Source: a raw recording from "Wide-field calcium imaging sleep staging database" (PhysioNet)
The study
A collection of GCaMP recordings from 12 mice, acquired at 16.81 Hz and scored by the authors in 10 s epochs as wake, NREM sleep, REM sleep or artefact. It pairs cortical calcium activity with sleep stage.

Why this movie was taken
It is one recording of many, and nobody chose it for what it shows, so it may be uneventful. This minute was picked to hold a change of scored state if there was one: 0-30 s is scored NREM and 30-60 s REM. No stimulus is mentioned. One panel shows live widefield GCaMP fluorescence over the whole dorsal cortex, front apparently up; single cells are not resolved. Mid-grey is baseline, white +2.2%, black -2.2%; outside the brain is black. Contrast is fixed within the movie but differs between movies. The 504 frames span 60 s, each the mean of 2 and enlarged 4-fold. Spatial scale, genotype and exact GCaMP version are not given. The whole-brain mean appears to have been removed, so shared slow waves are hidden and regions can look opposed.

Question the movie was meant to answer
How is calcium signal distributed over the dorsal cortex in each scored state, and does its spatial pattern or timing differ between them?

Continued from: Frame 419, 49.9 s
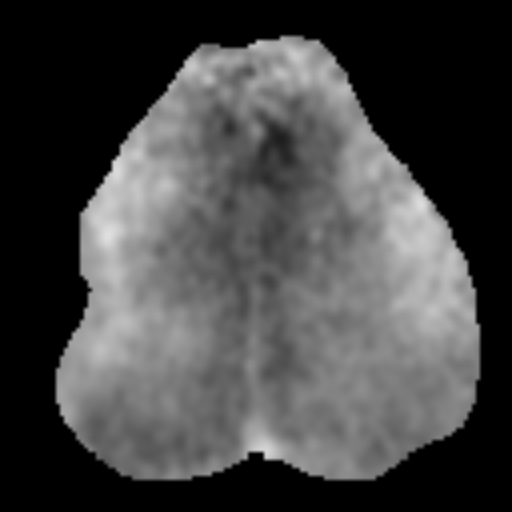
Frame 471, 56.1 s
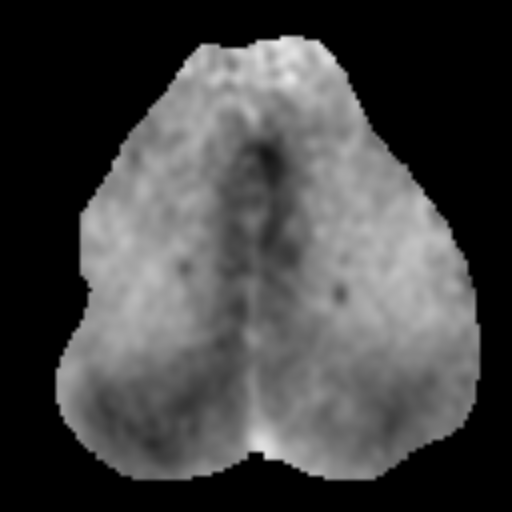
The REM-scored cortex sharpens its medial-to-lateral division while one visual cortex sinks slowly. Visual cortex in that hemisphere is low throughout and deepens from about -0.4% at 50-53 s to nearly -1% by 56.0 s, its partner much less. The motor low weakens around 51.9 s, returns broadly on both sides by 53.0 s, then narrows by 55.0 s to a deep strip beside the midline. By 56.1 s this strip runs back through medial parietal and probable retrosplenial cortex, which has also been sinking, and meets the visual low. Limb and parietal cortex stays near baseline and flank somatosensory cortex above it, joining the raised lateral cortex, so the deep parietal lows of NREM are now absent.

The visual low never lifts in these 6 s, so it is a slow shift rather than a string of down states. Medial areas and visual cortex are known to be strongly interconnected, so a network change lasting seconds is possible, as is a gradual rise in blood absorption. It runs against the retrosplenial and visual rise reported in REM (PMC9653484), though mean removal could exaggerate it as lateral cortex rises.

The parietal spots reappear by 50.9-51.9 s and persist in tissue near or above baseline, so their earlier loss was temporary and a vascular source is likelier.

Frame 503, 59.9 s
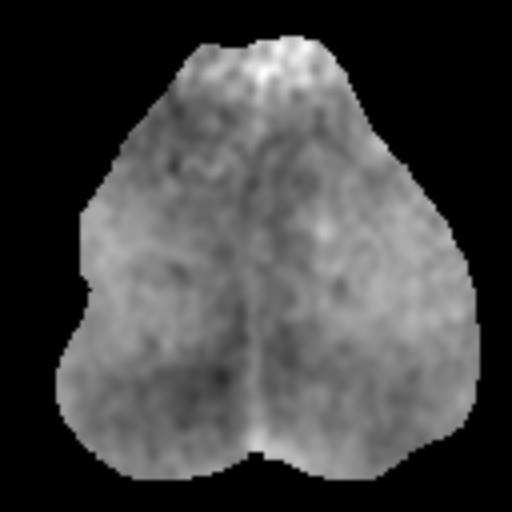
The REM-scored medial and visual network reaches its strongest relative low at 56.3-56.5 s, then comes apart. Paired strips of medial motor, parietal and probable retrosplenial cortex flank a brighter midline, so the low lies in tissue beside the sinus. Retrosplenial cortex reaches about -1.4% and visual cortex of one hemisphere -1.5%. The motor part of the strips fades by 57.0 s while that visual cortex stays low. Motor cortex on that side then dips out to its anterolateral part by 57.7-58.0 s. At 58.7-59.1 s retrosplenial and medial visual cortex is low again on both sides, without the deep motor strip, and partly eases by 59.4 s. Medial motor and visual circuits were thus strongly coupled for under a second, whereas the posterior areas fell twice, about 2.3 s apart, on top of the slow visual decline.

Both posterior lows come with a strong rise of the frontal pole on one side, close to the top of the scale at 56.3-57.5 s and again near 59 s, and the first also with bright vein-like lines running from the midline. The same pairing marked broad NREM lows, so a hidden cortex-wide calcium fall, blood-volume change or movement may have shaped these as well.

Somatosensory cortex stays relatively high, without NREM's deep parietal lows. That is a difference in pattern across one transition; mean removal leaves true activity levels unknown. Fine curved lines in frontal cortex at 59.9 s suggest vessels or slight movement.

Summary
The sleeping mouse's cortex works as linked regional circuits, coordinated across hemispheres probably by callosal and thalamic connections, and GCaMP reports their pooled calcium. In scored NREM (0-30 s), relative lows kept changing place. Posterior medial cortex was lowest at 0.0 s, then somatosensory and parietal cortex dipped twice by 2.4 s. A lopsided motor low spread into somatosensory cortex, peaked near 6.2 s and lifted from front to back by 6.9 s. Paired parietal lows then recurred, often every 0.5-1 s (12-13, 17-19 s), joined at different times by visual cortex (15.3, 25.2 s) or medial motor cortex (17.0, 27.0 s). This fits local down states, sometimes shared between regions, better than one repeated travelling wave. The map drifted rather than switched at 30 s, with visual cortex slightly raised from about 27 to 34 s. In scored REM, motor cortex became the commonest low, broken by nearly identical medial and parietal drops lasting about 0.1-0.2 s (30.9, 37.7, 39.6, 40.3, 44.4 s). Later a medial low contrasted with raised lateral cortex, visual cortex of one hemisphere sank over about 10 s, and the two were low together at 56.3 s before breaking up.

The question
The movie answers this partly. Spatial pattern differs in emphasis: NREM had parietal and somatosensory lows, later REM had medial motor, retrosplenial or visual lows with somatosensory cortex relatively high. The change was gradual: the average map of the last NREM 10 s correlates as well with the first REM 10 s (0.80) as with the first NREM 10 s (0.79). Suppressed motor cortex agrees with other REM imaging, but high somatosensory and low retrosplenial cortex do not (PMC9653484). Nor is this map a fixed REM signature: another mouse's NREM-to-REM recording (Ms6) showed a posterior medial rise, and another REM bout of this mouse (Ms5_fc6) a different map. Timing does differ modestly. Regional fluctuations at about 0.5-1 Hz had roughly 37% less power in REM, and those at 1-2 Hz about 29% less; Ms6 showed similar falls, though single 10 s epochs overlap. That fits weaker local slow activity in REM, but mean removal hides the shared slow waves, and one transition cannot separate state from drift.

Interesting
First, the motor low lasted seconds and curved around a probable limb area before invading it (4.5-6.0 s). Limb circuits may resist local sleep-related silencing. Confidence is moderate for the pattern and low for the cause; area mapping with local electrode recordings would test it.

Second, the frontal pole, often with the sinus, brightened during broad lows in both states (3.6, 9.9, 17.0, 25.2, 56.3, 58.9 s). They may expose a global calcium fall hidden by mean removal, or blood-volume change or movement. Confidence is moderate that they often pair; restoring the mean and comparing calcium-independent reflectance and motion traces would separate these explanations.

Third, the very brief drops were clear only after 30 s here, and the same pattern was not found in two other recordings of this mouse. The one at 44.4 s began about a second of extra activity in probable face areas. They could mark REM twitches, through brain movement or a cortex-wide burst. Confidence is high that they recur and low for the cause; whisker, eye and muscle recordings with full-rate frames would test it.

